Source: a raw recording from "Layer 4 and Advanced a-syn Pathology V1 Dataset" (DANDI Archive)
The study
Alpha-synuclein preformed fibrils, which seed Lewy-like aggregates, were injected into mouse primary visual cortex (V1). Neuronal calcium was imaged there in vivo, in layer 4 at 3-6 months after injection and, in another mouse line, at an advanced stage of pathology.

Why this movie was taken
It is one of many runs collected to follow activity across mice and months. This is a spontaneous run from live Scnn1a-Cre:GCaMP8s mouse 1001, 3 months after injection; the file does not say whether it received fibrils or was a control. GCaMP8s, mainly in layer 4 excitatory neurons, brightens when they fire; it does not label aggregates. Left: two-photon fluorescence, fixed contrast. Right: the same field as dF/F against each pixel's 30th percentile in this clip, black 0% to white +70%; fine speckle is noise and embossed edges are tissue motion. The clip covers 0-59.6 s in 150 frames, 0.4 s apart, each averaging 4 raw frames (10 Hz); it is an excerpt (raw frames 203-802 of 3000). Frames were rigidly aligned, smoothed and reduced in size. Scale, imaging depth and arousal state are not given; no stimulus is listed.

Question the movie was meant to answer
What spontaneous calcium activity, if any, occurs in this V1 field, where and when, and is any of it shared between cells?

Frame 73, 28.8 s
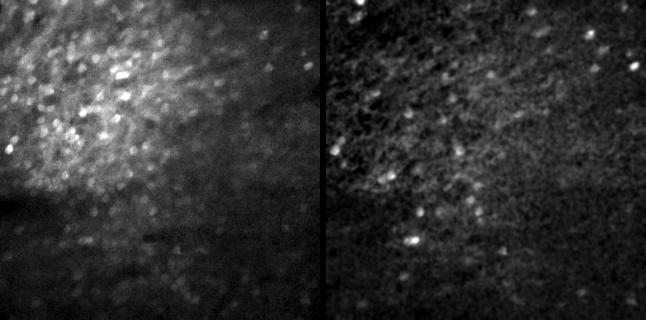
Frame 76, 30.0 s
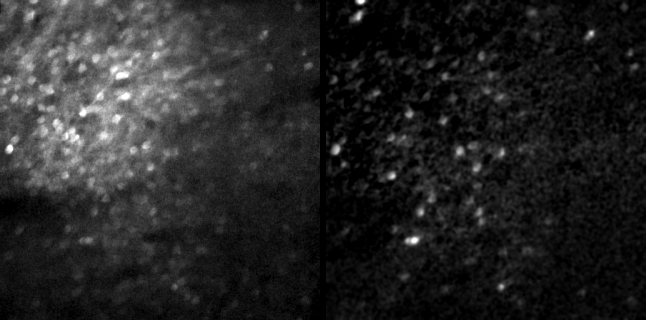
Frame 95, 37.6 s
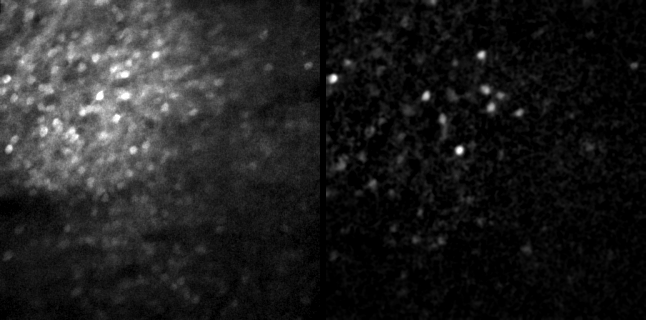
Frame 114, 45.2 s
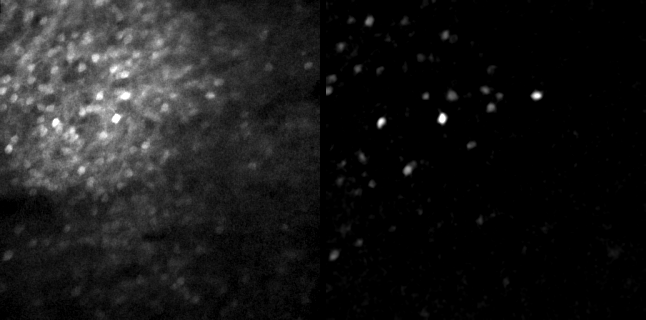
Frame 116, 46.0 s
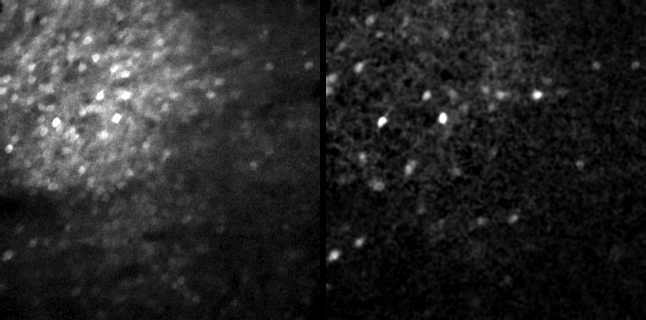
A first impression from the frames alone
A second set of cells returns, and follows the string group both times. Seen: the outer-edge neuron, a soma just inward of it, an inner cell in the lower territory, a weak upper-territory soma and the upper far dim-side cell are visible at 25.2-27.2 s (not all in every frame). By eye they are visible at matching positions at 56.0-59.6 s, some only weakly. Each time this set follows the string group by several seconds, so two population patterns appear in the same order about 30 s apart. Inference: this could be a repeated sequence of network states, perhaps tied to arousal or movement, or the brain moving through the same two depths in the same order. Two repeats cannot distinguish a sequence from chance.

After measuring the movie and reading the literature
Two cell groups brighten in order, twice
In a one-minute recording of mouse visual cortex, a loose group of neurons brightened after another group on both occasions seen, but slow shared activity alone would give as good a repeat somewhere in the minute about three times in ten.

The tests that would settle cause cannot be run: this clip has no locomotion, pupil or depth record, and covers 60 of 300 s. What can be tested is whether the cells return, whether the order holds, and whether chance or focus could do it.

The return is partial. After dividing each soma by its surroundings, four named cells (edge, inward, upper, far upper) rise in both windows, while the lower-territory cells return weakly or not at all. Across 209 ROIs, 5 of 19 are shared with 17 in the second window, 1.5 expected, which does not survive correction for 14 windows; and set 1 overlaps the following four seconds more. The string group returns more convincingly, 12 shared against 4.2 expected.

The order holds in 2 of 2 episodes even when cells are chosen in one and timed in the other: 14 of 18 and 11 of 15 set cells are higher in the later window, against 5 of 28 string cells each time. This is stronger than my first draft allowed. Yet it does not establish a sequence. Surrogates that keep shared covariance and slow spectra give two ordered returns this good somewhere in the clip in 31% of cases, and an equally good single diagonal in 31%. The fixed-place p of 0.003 is biased because the place was chosen by eye. The cell-independent shuffle is beaten, but it destroys ordinary co-activity.

Focus is now less likely. Texture away from cells barely recurs between set windows, and mixing in unrelated texture shows that the test would respond strongly to a plane change large enough to produce the shared cell change (0.77 expected, 0.044 seen). That is a simulation, and looser texture tests, block correlations and two poorly matching string patches point the other way. Firing is therefore inferred.

Movement may contribute: the pattern changes fastest near motion bouts (rho 0.45), but the two bouts mark different steps and none occurs at the second set onset. Averaging and alignment could not create lags of 4.5-6 s; excerpting could make two episodes look like a rule.

The same mouse's other 3-month run overlaps this tissue, but its cells do not match, so nothing repeats or fails there. Recurring V1 ensembles are known (PMC8376248), and oscillatory sequences were looked for and not found in visual cortex (PMC10781645). Nothing bears on alpha-synuclein, because the injection group is unknown. I conclude that this is a partial ensemble recurrence in a twice-seen order, of a known kind, with its cause untested.

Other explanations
1) Same two depths visited in order (about 8%). AGAINST: texture away from cells does not clearly recur between set windows (0.01-0.02 at strict exclusion, split-half reliability 0.12-0.19; 0.044). Calibration by mixing unrelated tissue texture into both set windows: a 5% mix gives 0.18, and the 20% mix that matches the shared ROI change (0.05 rms) gives 0.77. This simulates another plane and is not a real z-stack. Width ratio low/high amplitude 0.996; inward, lowB, upper and far-upper increments correlate 0.97-0.99 across episodes. FOR, all counted: looser texture tests followed the cells (r=0.71 dark pixels; set block at 96.4-97.4th percentile), though 0.17-0.71 in all six movies; texture anticorrelates between unlike windows (-0.09 to -0.15); single 80-px blocks correlate with activity components up to |0.80|, displacements at most 0.1 px; two string patches matched less well (duo 0.84, strB 0.85, centroids moving about 1 px); the edge cell's shape was not tested. 2) Movement or arousal as trigger (about 15%, can coexist with the best explanation). FOR: pattern-change speed follows residual image motion (rho 0.45, 0 of 124 rolls as high), change peaks 57-62 and 117-121, motion bouts 57-64 and 116-125. AGAINST: the first bout falls at string-to-set, the second at string onset; no step over 0.3 px from frame 126 to 149, when set 2 starts. Motion could also distort traces. 3) Stereotyped sequence (about 8%): order 2 of 2, p=0.31 under the shared null. 4) Brightness or processing alone (about 4%): local contrast removes the -11% to +14% global swings. Four-frame averaging at 10 Hz blurs only 0.4 s, less than the 4.5-6 s lags; integer alignment leaves sub-pixel residuals. The excerpt (600 of 3000 raw frames) cannot create the rises but can make two episodes look like a pattern.

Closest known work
PMC8376248 (opened passages) is nearest: mouse V1 layer 2/3 spontaneous ensembles recur within and across sessions with incomplete membership, and a supplement plots persistent seqNMF sequences. Same: returning co-active V1 groups. Differs: layer 2/3, longer recordings, shuffles. PMC10781645 (opened passages): minute-scale oscillatory sequences in entorhinal cortex, absent in visual cortex (19 sessions, 3 mice), where some cells were ultraslow and periodic. Same: slow V1 activity. Differs: known running, GCaMP6m, long sessions. What is left as new here is only a two-episode order in layer-4-targeted GCaMP8s cells, not above the shared null. PMC7318612 (opened passages): axial shifts of several microns in V1 during locomotion, mainly affecting boutons. PMC8643497 (opened passages): fibril-seeded mice, raised spontaneous activity and whisking-linked correlation in somatosensory cortex; no sequence in the passages read. PMC8853659 (opened passages): pupil-linked cascade in human MEG, analogy only.

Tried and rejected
My first draft said that no other movie shares the field. That was wrong: the same mouse's other 3-month run aligns with the lower field (r=0.40, peak 11.1 SD against 4.0-5.9 in 14 control alignments; same dark vessels). But cells match within 3 px in only 9.6% of 73 overlapping ROIs (controls 0-12%), pair correlations are not preserved (-0.009, p=0.69), and 1 of 5 core cells lies in the overlap; so it is no cell-level test. At the nominal positions set lagged string by about 4.8 s (r=0.53), uninterpretable without matched cells or a null. First texture test rejected for bright-cell rings; replaced by masked normalisation (17, 26). Alignment borders (15): none visible. Rise/decay asymmetry (20) did not separate firing from focus.

